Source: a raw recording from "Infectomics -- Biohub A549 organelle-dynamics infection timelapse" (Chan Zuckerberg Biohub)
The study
A collection of live timelapses of A549 human lung adenocarcinoma cells carrying fluorescent reporters, imaged on the Mantis label-free and light-sheet microscope to follow organelles during flavivirus infection. With this marker, 45 fields with Zika virus at MOI 5 and 9 uninfected control fields were filmed.

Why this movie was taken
It is one of the Zika virus (MOI 5) fields, not chosen for what it shows; it may be uneventful. Left panel: fluorescence, green = SEC61B (endoplasmic reticulum), magenta = pAL17 (viral infection reporter). From general knowledge, not the record, sensors of this kind are anchored in the ER and move into the nucleus once cut by the viral protease. Right panel: label-free phase of the same field, one plane. 57 frames, 30 min apart, from 5 h to 33 h after infection (taking the archive's 'hours post perturbation' as the first frame); virus addition is not filmed. 0.260 µm per pixel. Frame 9 is empty in the archive and shown black. Fluorescence is a projection that may not span the cells' whole depth, reduced in size, at gamma 0.7 and fixed contrast; the brightest parts can saturate. Bleaching, drift and focus are uncorrected.

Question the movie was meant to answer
Do the ER marker, the infection reporter and the cells' shape change over time after Zika virus exposure, and if so when and in which cells?

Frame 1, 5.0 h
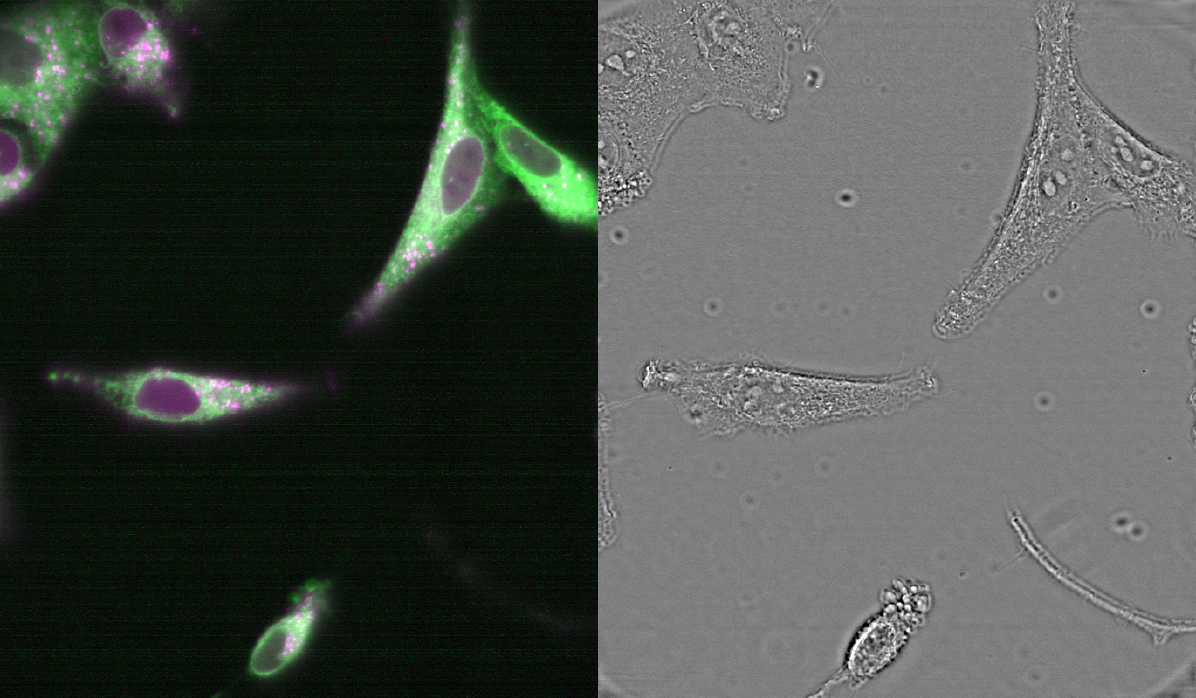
These A549 lung carcinoma cells carry SEC61B, a subunit of the ER translocon that marks the membrane Zika virus depends on. After entry, the viral RNA is translated at the ER into one polyprotein. Viral NS2B-NS3 and host proteases cut it, and replication compartments then form by remodelling ER membrane. The pAL17 reporter probably reads out that viral protease by moving from the ER to the nucleus once cut, so the film tests when each cell makes active protease and whether its ER and shape then change.

At 5 h the ER looks normal in most cells: SEC61B outlines each nuclear envelope and fills the cytoplasm as a fine network reaching into the tapered ends, with no dense perinuclear mass. The spread and spindle-shaped cells are well attached, with clear nucleoli in the phase image of the touching pair. The small lowest cell is already compact, with vesicles or blebs at one end, so it may be stressed or poorly attached.

pAL17 is already in the nuclei, at similar levels in the lone spindle cell and the tapered cell of the pair, and about half that in its partner; the tapered cell's dense SEC61B makes its nucleus look weaker than it is. Uninfected cells filmed in parallel carry similar nuclear signal at this hour, so this is probably baseline leakage, and each cell's later rise matters more. The cytoplasmic reporter puncta are probably lysosomes holding degraded reporter.

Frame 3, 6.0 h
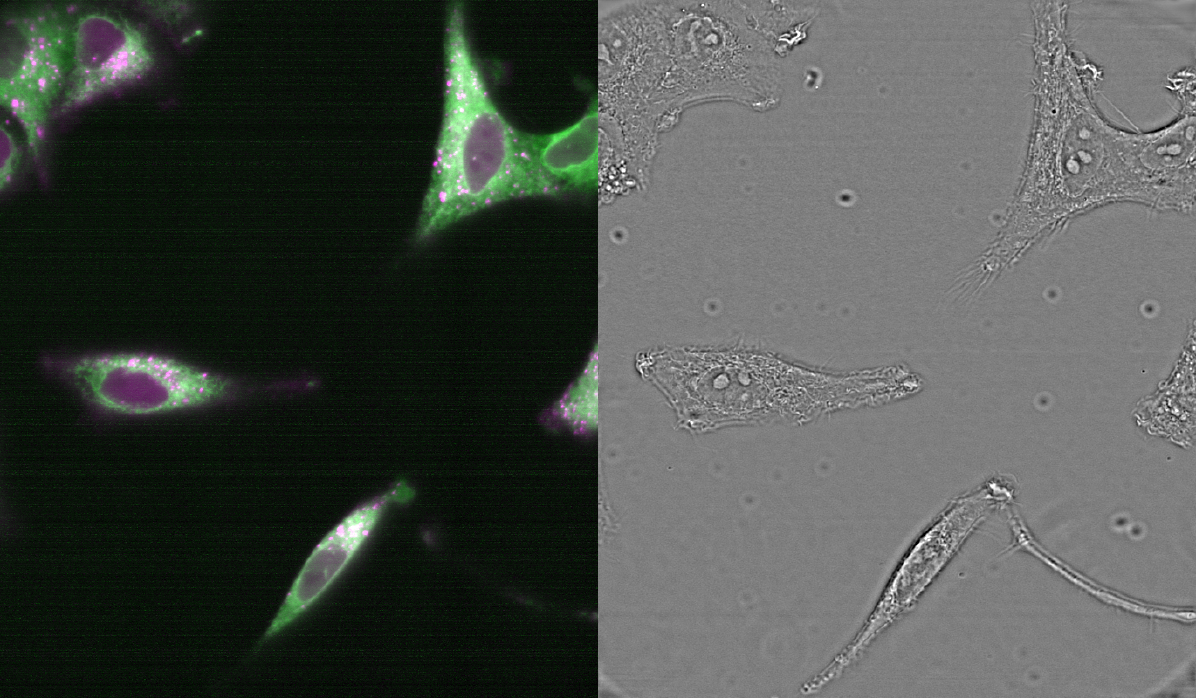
The cells are mostly crawling and reshaping, with no clear sign yet of viral protease activity or ER remodelling. The lowest cell, compact and blebbed at 5 h, stretches into a long spindle within the hour and its tip now meets a neighbour's thin process. My suspicion of lasting stress therefore looks wrong; it was more likely in a contracted phase and is re-spreading.

In the touching pair, the tapered end shortens and leaves fine fibres on the substrate, probably retraction fibres held by old adhesions, while the cell broadens toward its partner. Its reporter puncta, clustered in that tail at 5 h, scatter around the nucleus, as expected of motile vesicles such as lysosomes. The lone spindle cell pulls in one end, then re-extends it.

Nuclear pAL17 stays about level in the pair and the lone cell, which favours a baseline signal. The lowest cell's nucleus looks slightly brighter, but its shape change could explain that. SEC61B remains a perinuclear rim and network without a dense new mass.

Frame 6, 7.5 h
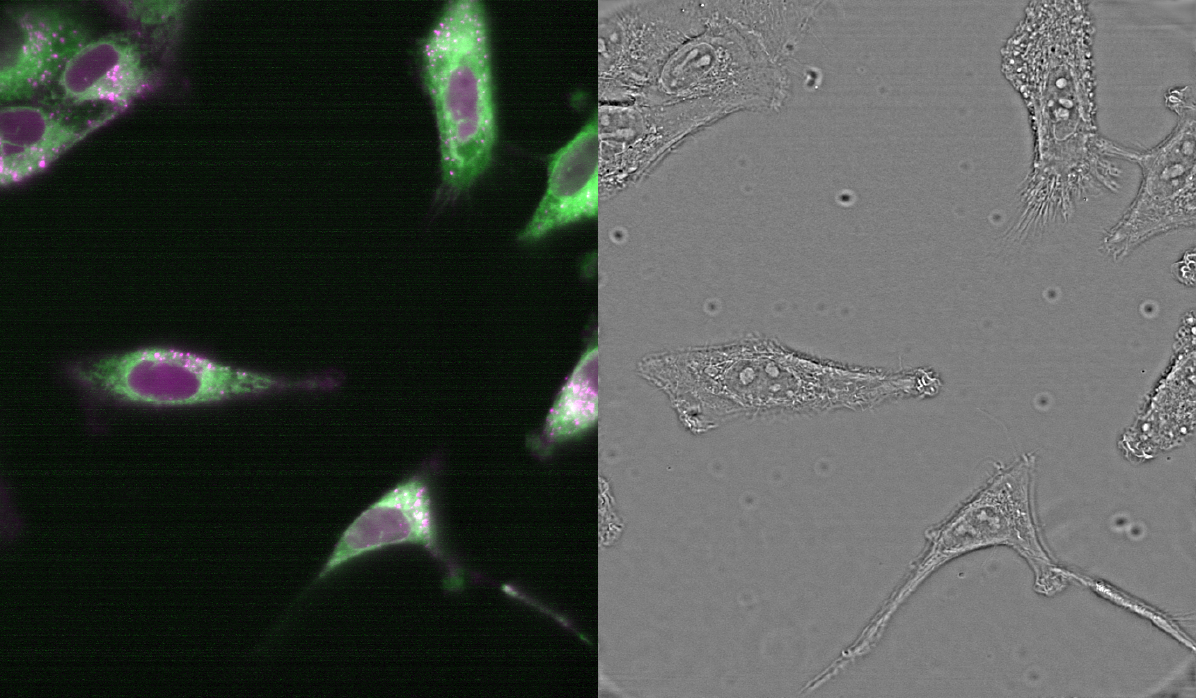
The cells are still dominated by motility, and the touching pair is pulling apart. Their broad junction narrows by 6.5 h and is drawn into a thin strand by 7.5 h, probably because contraction outpulls the remaining cell-cell adhesion. The first cell withdraws its tapered tail, leaving a fan of fibres on the substrate, which supports the retraction-fibre reading. Its partner puts out a lobe at 7 h, then a pointed protrusion.

The lowest cell turns from spindle to triangle, its nucleus becoming less elongated as it extends a second arm along the neighbour's process. Part of that process now contains SEC61B and pAL17 signal, so ER and reporter vesicles have probably moved into it. The cell at the right edge contracts at 7 h, then re-elongates.

No nucleus shows a convincing sustained rise in pAL17: the first cell and the lone spindle cell drift up by less than a fifth, the partner stays low and level, and the lowest cell's gain comes as its nucleus changes shape. The ER keeps its rim and network, so these shape changes look like ordinary migration rather than viral damage.

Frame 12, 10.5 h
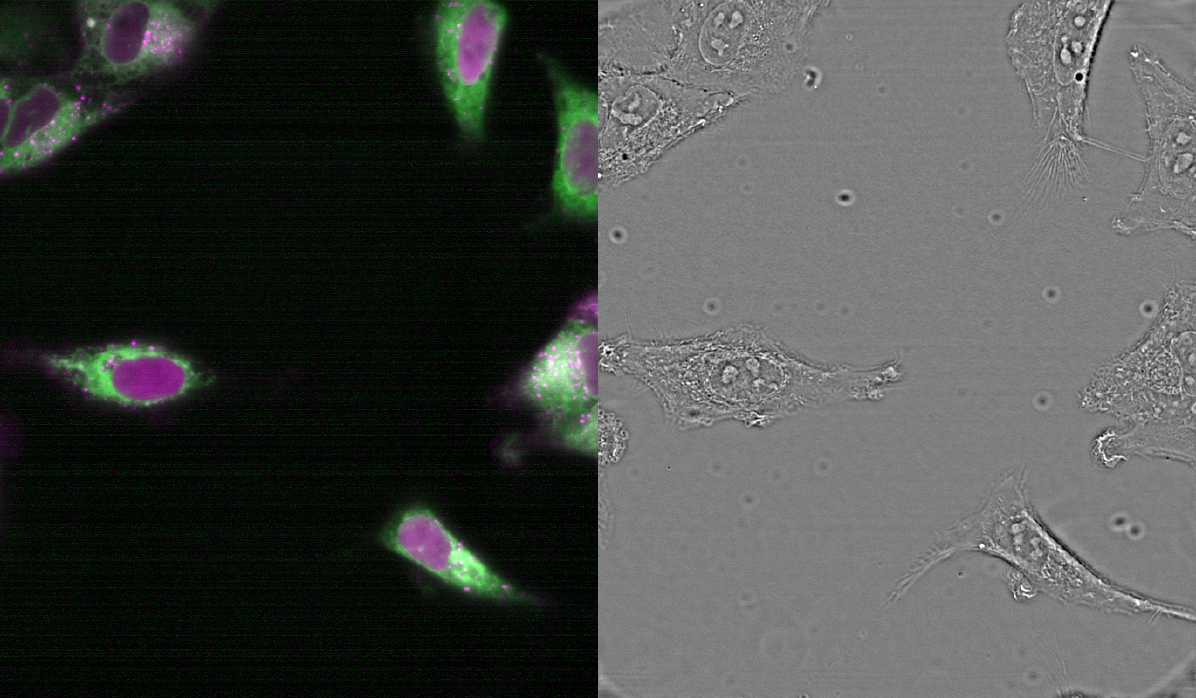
Some cells may now be making active viral protease: this is the first interval in which nuclear pAL17 rises and stays up. It climbs by roughly 30 to 70% between 7.5 and 10.5 h in four cells: the lowest cell, both cells of the separating pair and the lone spindle cell. The first cell is already brighter by 8 h; its partner rises most in proportion, from the lowest start. The upper-left group's nuclei stay dim, which argues against a field-wide brightness shift. Cleaved reporter entering nuclei fits best, and a similar dengue reporter begins to translocate at about 8 h (PMC9640912), but nuclear thickness, focus or rising expression could contribute. The fading of cytoplasmic reporter puncta is weaker evidence, because puncta also decline in uninfected cells.

SEC61B shows no convincing remodelling. Its mass beside the lowest cell's nucleus follows that cell's repolarisation: it withdraws its long arm and elongates along the neighbour's process, leaving the nucleus at the rear. The lone cell shortens one tail and extends the opposite end, while the pair stays joined by a thin tether, so motility continues.

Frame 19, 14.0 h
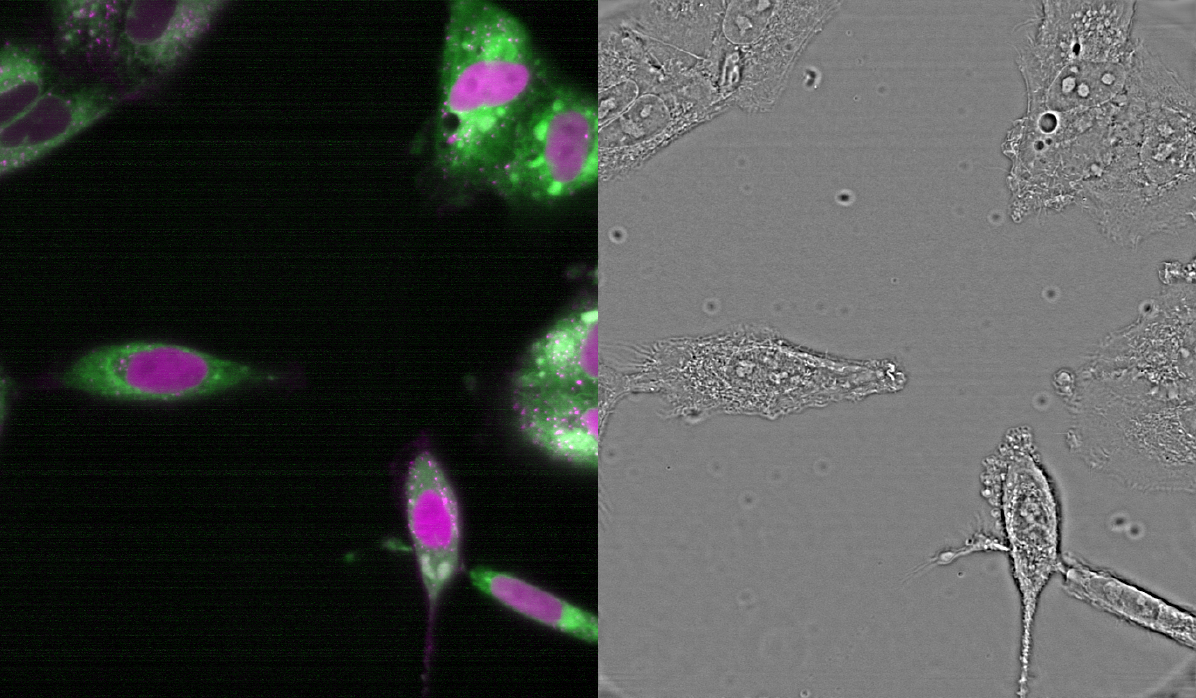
The ER is now changing in several cells with reporter-positive nuclei, the first plausible sign of viral remodelling. In the separated pair, SEC61B gathers into bright, compact masses from about 13 h, while nuclear pAL17 rises further in both cells. The upper-left group keeps dim nuclei and lacks such masses, so the two changes may be linked. Zika-induced ER rearrangement is a good candidate, but ER stress or SEC61B overexpression could also cluster membrane. The lowest cell's SEC61B also condenses beside its nucleus, so repolarisation alone now looks too simple an explanation. The lone cell, despite its strong nuclear signal, shows no dense masses.

The pair meets again by 12 h and spreads into broad contact by 14 h; one cell gains large phase-visible vacuoles, the biggest excluding SEC61B. A strongly reporter-positive cell crawls in from below and crosses the lowest cell, which elongates away, apparently leaving an SEC61B-containing remnant of its old arm. Because the newcomer arrives already bright, its infection timing is unknown.

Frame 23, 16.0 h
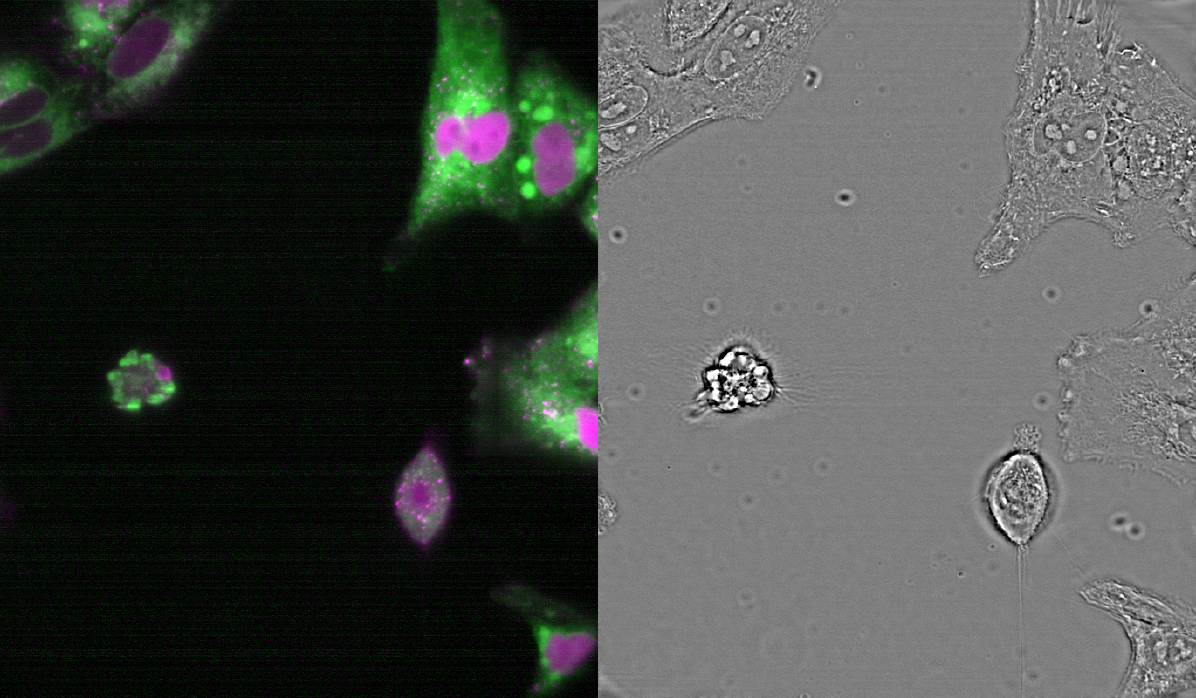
The lone spindle cell dies abruptly, probably by apoptosis: well spread at 14 h, by 14.5 h it has collapsed into phase-bright blebs on retraction fibres. SEC61B breaks up into the blebs and the nuclear pAL17 signal is lost, as if the nuclear barrier had failed; a small reporter-positive body appears by 15 h. Infection could well have triggered this, because its nuclear pAL17 had climbed by about two thirds since 5 h, although it never formed dense ER masses.

The strongly positive newcomer rounds up and withdraws its tail. Its nuclear pAL17 has fallen since 14.5 h, by about 40% at 16 h, with little gain in the cytoplasm. Breakdown of the nuclear envelope, from early death or mitotic entry, could release the reporter, but the cell's total signal has also halved since 13.5 h, so reporter is being lost too or lifted out of the imaged depth.

In the first cell of the pair, the strongly reporter-positive nucleus folds around SEC61B-rich cytoplasm while the vacuoles vanish. In other Zika-infected cells the replication compartments are dense perinuclear ER (PMC7708840, PMC10754076), and such a mass could press into the nucleus, strengthening the viral reading. Its partner's ER masses become rounded globules, while the upper-left nuclei stay dim.

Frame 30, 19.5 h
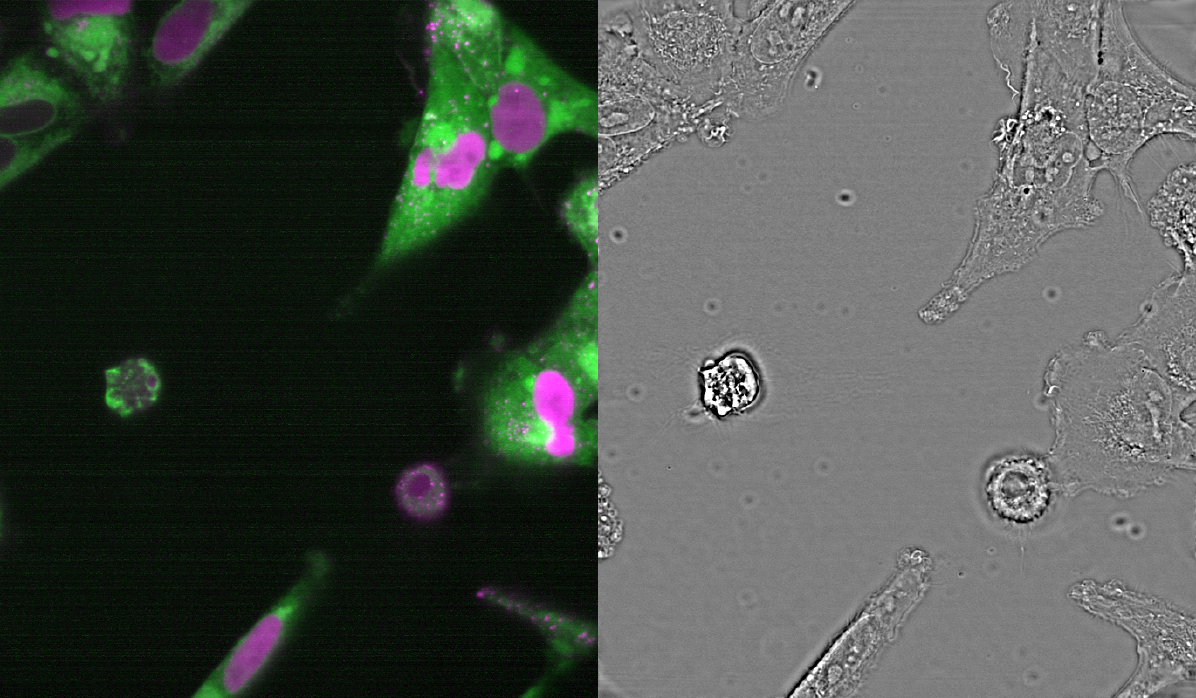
Nuclear deformation around dense ER now appears in a second strongly pAL17-positive cell, so it is less likely to be one cell's oddity. As the large right-edge cell moves into view, its nucleus cups a compact SEC61B mass at 17 h and is dumbbell-shaped by 18 h. This fits Zika replication centres, though nothing here marks them directly. The first cell of the pair keeps its lobed nucleus and adds a vacuole that excludes SEC61B, enlarges from 18 to 19 h and is gone by 19.5 h; such rapid turnover suggests a macropinosome or swollen endosome. Its partner keeps fewer ER globules.

The newcomer becomes spherical by 18 h and stays so without dividing, its reporter signal still falling. That makes ordinary mitosis less likely, leaving mitotic arrest or slow death; it lacks the lone cell's violent blebbing, and the lone cell's corpse only compacts.

One upper-left nucleus gains modest pAL17 while its neighbours stay dark, perhaps later protease activity. A reporter-positive spindle cell crawls in from the edge, showing only small SEC61B-bright spots in the part that is in view.

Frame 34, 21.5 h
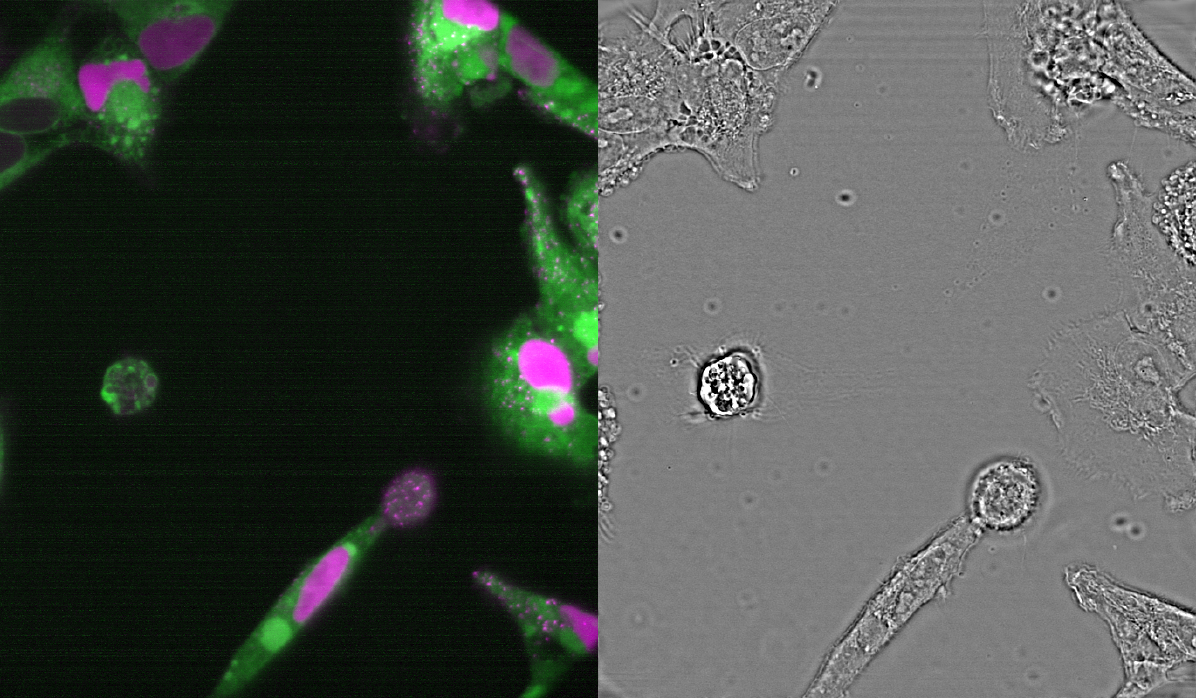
The first cell of the former pair appears to die abruptly, the second sudden loss here and the first in a cell whose nuclear pAL17 rise and ER remodelling were followed beforehand. Two vacuoles excluding SEC61B are present by 20 h, enlarge at 20.5 h and vanish by 21 h. By 21.5 h its spread body and lobed nucleus are gone, leaving SEC61B clumps with diffuse reporter in a blebbed mass. Virus-induced death fits, perhaps with failed vacuole regulation, though the cause remains unproven. Its partner survives, beside a different, strongly reporter-positive cell with a dense ER mass that moved in from above from 20 h.

Nuclear deformation now appears in a third cell: the strongly positive nucleus coming into view in the upper-left group caps a rounded SEC61B mass, then bends further. In the right-edge cell, dense ER nearly separates the two nuclear lobes.

The rounded newcomer loses its distinct nuclear compartment by 20.5 h, without dividing, favouring slow death. The spindle cell now touching it has a dense SEC61B globule behind its reporter-positive nucleus.

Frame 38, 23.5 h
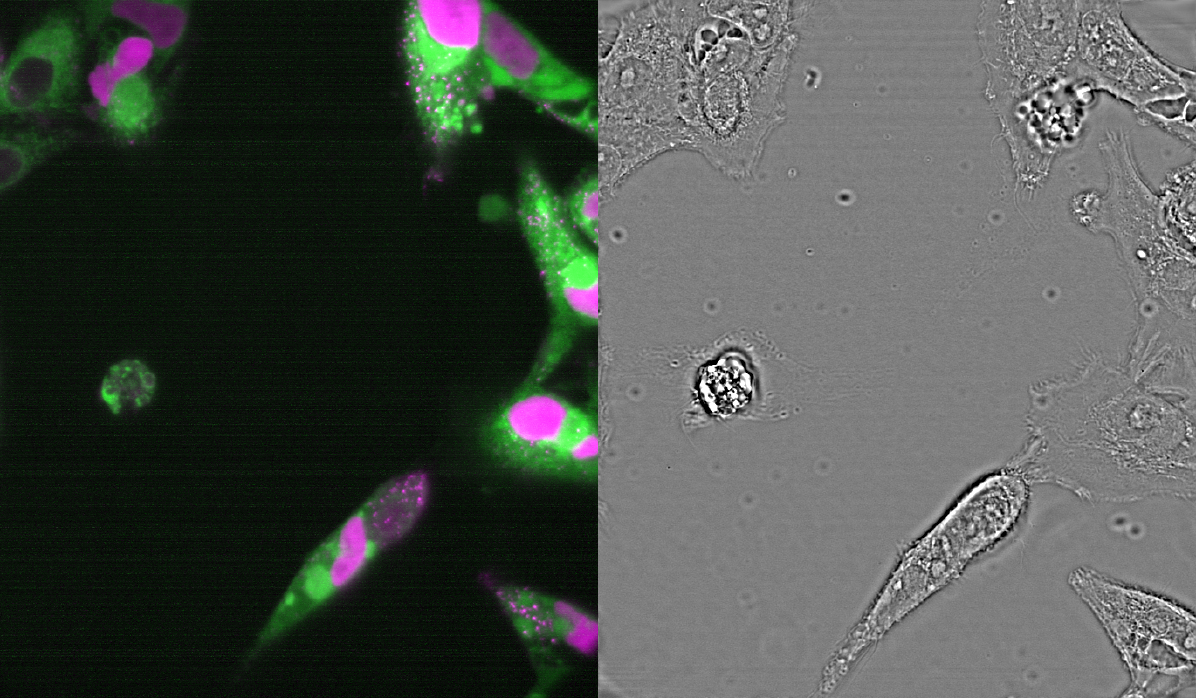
The rounded newcomer re-spreads without dividing, so my slow-death reading now looks wrong. It elongates against the spindle cell by 22 h, and by 22.5 h forms one tapered outline with it that later touches the right-edge cell. Exit from a prolonged mitosis without division could explain this, but nuclear pAL17 does not clearly return; the spindle cell may instead be wrapping or engulfing it.

Nuclear distortion continues beside dense ER. The upper-left strongly positive nucleus becomes narrow-waisted by 23.5 h, while nearby nuclei remain dim. A further right-edge cell comes into view with its positive nucleus abutting a rounded SEC61B mass, again fitting ER-derived replication centres. Its upper process retracts by 23.5 h; a nearby SEC61B-containing body could be shed from it or from the dead cell.

The dead cell's remains compact into refractile blebs lying over the strongly positive cell that came in from above, next to the surviving partner, supporting the earlier death call.

